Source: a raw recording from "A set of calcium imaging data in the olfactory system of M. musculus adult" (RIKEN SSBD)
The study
Two-photon GCaMP imaging in living mice of sensory neuron cell bodies, their axon terminals in glomeruli, and mitral/tufted cells, comparing activity during nasal airflow and during odors at several dilutions.

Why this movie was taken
It is one trial of a concentration series that also has other dilutions, another odor (octylamine) and blank trials. The mouse is tracheotomized, with artificial sniffing, one cycle per 0.6 s (inferred). GCaMP3 reports calcium in mitral/tufted cells of the olfactory bulb (dendrites in glomeruli, inferred). Odor: 'Pna' (probably phenethylamine) at 1:8100, read from the file label. Stimulus and sniff times are not recorded; odor onset at about 55 s is inferred from sampled trials of the series. Both panels show the same 509 x 24 µm strip. Top: fluorescence in gray. Bottom: dF/F against the mean of 48-53 s, blurred 4 µm: black no change, red +30%, yellow +80%, white +150% or more, blue -25%, cyan -50%. 207 frames, 0.106 s apart, each the mean of 3 scans, cover 48.0 to 69.8 s of a 73 s recording. No motion or bleaching correction; narrow strip, single plane.

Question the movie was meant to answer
Does mitral/tufted cell calcium change around the odor time at this dilution, and if so where, when and in which direction?

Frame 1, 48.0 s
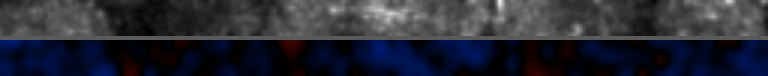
Mitral and tufted cells are the output neurons of the olfactory bulb. Each typically sends one apical dendrite into a single glomerulus, where axons of sensory neurons sharing one receptor type release glutamate onto its tuft. Local periglomerular and short-axon cells shape that drive and can suppress it, so an odor may raise calcium in some glomeruli and lower it in others. GCaMP3 reports this calcium with a lag of some hundreds of milliseconds. Nasal airflow alone can also drive sensory neurons, some of which are mechanosensitive, so artificial sniffing may impose a rhythm before any odor arrives. The trial asks whether a weak dose, 1:8100, adds to or subtracts from that background.

At 48.0 s, about 7 s before the inferred odor onset, the dendrites are at rest or in ongoing activity. GCaMP3 fluorescence forms several textured patches, roughly 70–150 µm wide and probably glomerular tufts, separated by dimmer tissue. Most brighter patches sit slightly below their own 48–53 s mean, while weak increases are scattered mainly through dim areas, where noise weighs more. The shared dip could be a low point in sniff-locked or spontaneous input, or a small focus shift; one frame cannot tell.

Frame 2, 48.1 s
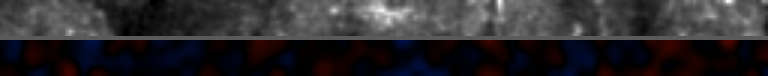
The mitral and tufted dendrites are back near their own average calcium, with no glomerulus standing out. The dip shared by the brighter patches at 48.0 s, about 5%, has gone within 0.1 s, leaving small, weak increases and decreases intermixed within the same putative tufts. Dendrites of one glomerulus share sensory input and are electrically coupled, so a real change in drive should move a whole tuft together; this fine mixture looks more like photon noise.

The shared recovery itself is a different matter. It is not too quick for GCaMP3, whose rise took roughly 40–60 ms in heart cells [PMC4630588], so the early rise of a sniff-locked input would fit. A slight return of the tissue to focus is also possible, and two frames cannot separate them. Recurrence at about 0.6 s would favor the sniff. For now, these fluctuations set the floor that any odor response must exceed.

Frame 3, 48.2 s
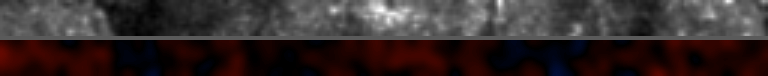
The mitral and tufted dendrites now appear to be rising together, slightly above their own average, in several glomeruli at once. Weak GCaMP3 increases, averaging roughly 5% per tuft, fill most of the brighter patches. In the patch at one end of the strip, the increase stops at its border with the darkest tissue, which stays level. A change in laser power should have lifted all the tufts by the same proportion. One patch between the central and far tufts does not join in, although it is as bright as the others.

From below the mean at 48.0 s to above it now, the shared change has taken about 0.2 s. A coordinated component is therefore present as well as photon noise. Airflow-driven sensory input reaching many glomeruli, but not all, would fit; movement through the focal plane remains an alternative. With odor still about 7 s away, this is background; a fall and return near 0.6 s would favor sniffing.

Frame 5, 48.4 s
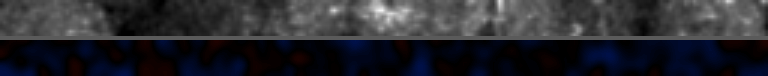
The mitral and tufted dendrites are back at or slightly below their average, so the shared rise has already collapsed. Increases of about 3–5% still filled the end and central tufts at 48.3 s, then gave way within about 0.1 s to scattered small decreases. The patch between the central and far tufts did not take part in the rise and does not take part in the fall.

The drop is fast but small. GCaMP3 signals decayed over roughly 220–250 ms in heart cells [PMC4630588], so calcium being cleared between two bouts of sensory input could produce a few percent of dimming in this time. Tissue slipping through the focal plane could do so too, but it would tend to brighten some parts of a tuft as it dims others, whereas each participating tuft moved mainly in one direction. The rise and fall so far span about 0.4 s and the fall may not be over, so this is not yet a rhythm that can be matched to the sniff.

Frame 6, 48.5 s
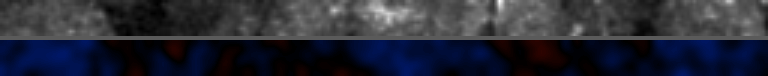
The mitral and tufted dendrites sink further below their average across the end patches and the central patch, while the patch between the central and far tufts stays level or slightly raised. GCaMP3 is down by roughly 5–7% almost uniformly through the larger tufts, so this is a coordinated change rather than photon noise. The patch that stays out is the one that did not join the shared rise at 48.2 s.

A bright patch that does not dim rules out a simple laser dip. Glomeruli whose receptor neurons respond differently to airflow would behave this way, with strongly driven tufts emptying of calcium between sniffs while a weakly driven or later one does not. Movement through focus could also spare one patch, but it would be less likely to dim each of the others so evenly. The low at 48.5 s follows the one at 48.0 s by at least 0.5 s, compatible with a 0.6 s sniff cycle.

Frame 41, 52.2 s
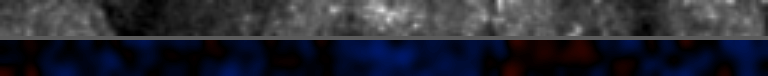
The mitral and tufted dendrites keep the same background rhythm as before, with no lasting gain or loss of calcium ahead of the inferred odor onset, still about 3 s away. GCaMP3 rose together across the end and central tufts at 51.8–51.9 s, fell through the mean at 52.0 s and was low by 52.1 s. The swing repeats every 0.60 s, about 5–6% to either side of the mean in the end and central tufts, so it is locked to the artificial sniff.

Airflow-driven sensory input is the likely source. Airflow alone is reported to activate the sensory axons of about half of all glomeruli [PMC13116878], and here too some tufts swing while an equally bright neighbor hardly does. The patch between the central and far tufts shows only a trace of the rhythm, under 1%, peaking about 0.2 s after the others, so it stays level or slightly raised while they are low. Mitral and tufted cells are known to prefer different sniff phases. Sniff-locked tissue motion is less likely, because the tissue shows almost no shift in the plane and each swinging tuft changes in one direction throughout. An odor response must be judged over whole cycles.

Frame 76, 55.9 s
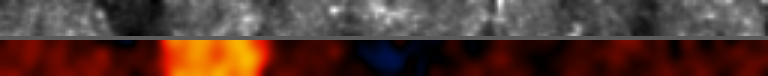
One glomerulus has been recruited: its mitral and tufted dendrites now carry far more calcium than before, probably because the dilute odor activates the receptor type feeding it. GCaMP3 is up by about 55% on average, 60% or more in places, across a sharply bordered zone 60–70 µm wide, beside the dark gap next to the end patch. Focus movement would hardly lift one tuft this much while its neighbors stay within about 10–15% of baseline. I earlier counted this zone as dim tissue; it is better read as a quiet glomerulus, which showed only a 2% sniff rhythm before the odor.

The increase began at 55.2–55.3 s and reached 33% by 55.4 s, sagged to 22% at 55.6 s, then climbed to about 55% by 55.9 s. A fresh pulse of sensory input with the next sniff fits this well.

The central tuft loses its sniff-locked rise in the first odor cycle, staying at or just below its mean around 55.5 s when the rhythm should have carried it about 5% above, while the near end patch still rises. Brief lateral inhibition by periglomerular or short-axon cells is probable, and the same loss recurs in other trials of this odor.

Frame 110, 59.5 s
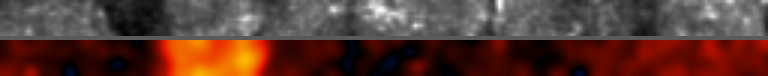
The recruited glomerulus is still being driven about 4 s after the inferred odor onset, so this dilution evokes a sustained response rather than a brief transient. Its mitral and tufted dendrites peaked near 55–60% above baseline in the second and third odor sniffs and now swing between roughly 28% and 51% within one cycle, never returning to rest. Sensory input probably renews calcium before the previous load clears. The swing is about six times larger than before the odor, while the neighboring end tuft's has barely grown, so each sniff must be delivering odor-driven input rather than moving the tissue.

A weaker, broader change joined from about 56 s. The far-end tuft and adjoining tissue have risen, averaging about 15% over a cycle and now swinging between roughly 10% and 23%; the other tufts are up by about 5–10%. The far-end peak and trough come about 0.1 s after those of the strong glomerulus. Slower recruitment through lower-affinity receptors or lateral excitation is possible at the far end; scattered light or focus drift could add to the small widespread rise.

The central tuft again rises clearly above baseline in each cycle, so the inhibition seen at onset was not sustained.

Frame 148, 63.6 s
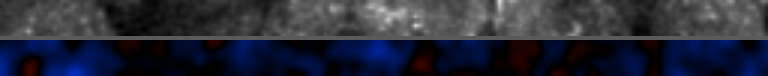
Odor removal ends one response and sets off another. The recruited glomerulus lost its drive: its sniff peaks fell from about 50% at 60.2 s to 28% at 61.3 s, and GCaMP3 was near baseline by 62.0 s, probably because the odor left and receptor drive stopped. No later sniff revives it.

As it faded, the mitral and tufted dendrites at the far end burst. GCaMP3 there jumped from about 12% at 61.1 s to 55% at 61.4–61.5 s, up to 80% in places, across the far tuft and the smaller patch beside it, then fell below 10% by 62.3 s after a weaker second sniff. Tissue nearby changed little, so focus cannot explain it. This looks like an offset response: release from inhibition that had held these cells back, a rebound, or receptors favored by the falling concentration. Cells around glomeruli that respond to odor offset are known in the mouse bulb [PMC3578271]. The central tuft also gave slightly enlarged sniff peaks near 62.1 s.

The background rhythm continues in the central tuft, but is weak in the recruited glomerulus. Its side away from the dark gap sits about 6% below baseline from 62.4 s. Lingering inhibition could lower calcium there, though local bleaching or a small focus shift is possible.

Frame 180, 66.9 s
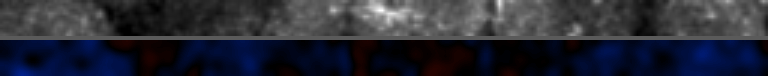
The recruited glomerulus remains at rest nearly 5 s after its response ended. Its mitral and tufted dendrites show no rebound and no late odor response, which fits odor-driven receptor input having ceased. GCaMP3 in the far-end tuft also shows no second burst.

The background rhythm persists, clearest above baseline in the central tuft: it is about 7% below its mean near 66.5 s, passes its mean at 66.7 s, peaks about 4% above it at 66.8 s and is back at its mean by 66.9 s. The two end tufts rise at about the same time but mostly only reach their pre-odor mean. Airflow-driven sensory input probably continues.

The side of the formerly active glomerulus away from the dark gap is still about 6% low, averaged over the sniff, and has hardly changed since the odor ended. The far tuft also sits low, but it drifts the same way in a blank trial of this field, whereas this glomerulus does not. Its low level is therefore probably a consequence of the odor response, by lingering inhibition, lost airflow drive or bleaching while it was bright; these cannot be separated here.

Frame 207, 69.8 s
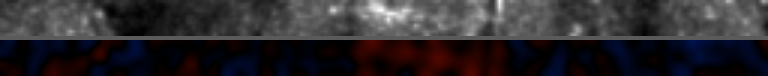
The mitral and tufted dendrites end the recording in background activity, with no late odor response: the recruited glomerulus stays near its pre-odor GCaMP3 level throughout another cycle. The central tuft falls from just above its mean at 69.2–69.3 s to roughly 7% below at 69.5–69.6 s, then rises to about 5% above by 69.8 s. Its low and peak come about 3.0 s after those near 66.5 and 66.8 s, matching five 0.6 s sniffs. The neighboring patch toward the far end again does not join that low, so its weak, later rhythm outlasts the odor. Airflow-driven input explains this best.

The side of the formerly active glomerulus that stayed low approaches its mean at 69.8 s, but this is one frame at the rising part of the sniff; averaged over the last cycles it is still about 5% low, so recovery is slight at most.

This trial therefore shows one strong, reversible increase during the odor, a weaker far-end rise that ends in a sharp offset burst, and at most a brief suppression of the central tuft at onset. A blank trial of the same field shows neither the strong increase nor the burst.

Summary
Mitral and tufted dendrites pool receptor-specific sensory input within glomeruli, and local inhibition can shape it. Before odor (48.0–55 s), dendrites in several putative tufts swung about 5–6% to either side of their mean every 0.60 s, in step with the artificial sniff. Airflow-driven input is the likely source: in an octylamine trial of this field the swing nearly vanishes from an end tuft while that tuft is suppressed, although the far tuft keeps its own, which tissue motion would not do. At about 55.3 s one quiet glomerulus was recruited: GCaMP3 rose about 33% in two frames. It peaked at 55–60%, about 70–75% in places, near 56–56.6 s, then followed each sniff on a raised, slowly declining plateau. It weakened from about 61 s and was near rest by 62.0 s, probably because the odor left. The far-end dendrites, raised about 15% from 56 s, then burst to about 55% at 61.4–61.5 s and settled by about 62.9 s. Background swings persisted to 69.8 s, with no late response. The detector offset is included, so true fractional changes are larger.

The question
Yes. Calcium increases strongly in one glomerulus 60–70 µm wide beside the dark gap next to an end patch, at about 55.3–61.9 s. The far end rises weakly during the odor and sharply at its end, an offset response. Suppression is small: the central tuft loses its sniff-locked rise in the first odor cycle, about 4% below expectation, and one side of the recruited glomerulus stays about 5–6% low afterward. A blank trial shows neither the increase nor the burst, and the same odor at 1:100 and 1:300 shows both, so odor is the probable cause, although its timing was not recorded. The 1:8100 response is no weaker than at those higher doses.

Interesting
1. The far-end burst starts as the recruited glomerulus loses its drive. Release from inhibition, rebound, or receptors favored by falling concentration could cause it. Very sure of the event, unsure of the cause; vary odor duration, measure delivery with a photoionization detector and image sensory terminals in the same glomeruli.

2. Airflow and odor responses separate. The recruited glomerulus swung only about 2% with the sniff before odor but about 12% during it, and its peak moved about 0.1 s earlier than the airflow rhythm; the central tuft swung throughout. Its receptor neurons may respond weakly to airflow and early to this odor. Fairly sure of the pattern, less of the cause; stop or change airflow, with a calcium-insensitive marker for motion.

3. The patch between the central and far tufts peaks about 0.2 s after its neighbors, before and after odor, in this trial and in the blank. A later sniff phase is the likely reading, but the swing is only about 1%. Moderate confidence; vary the sniff rate and image sensory terminals.

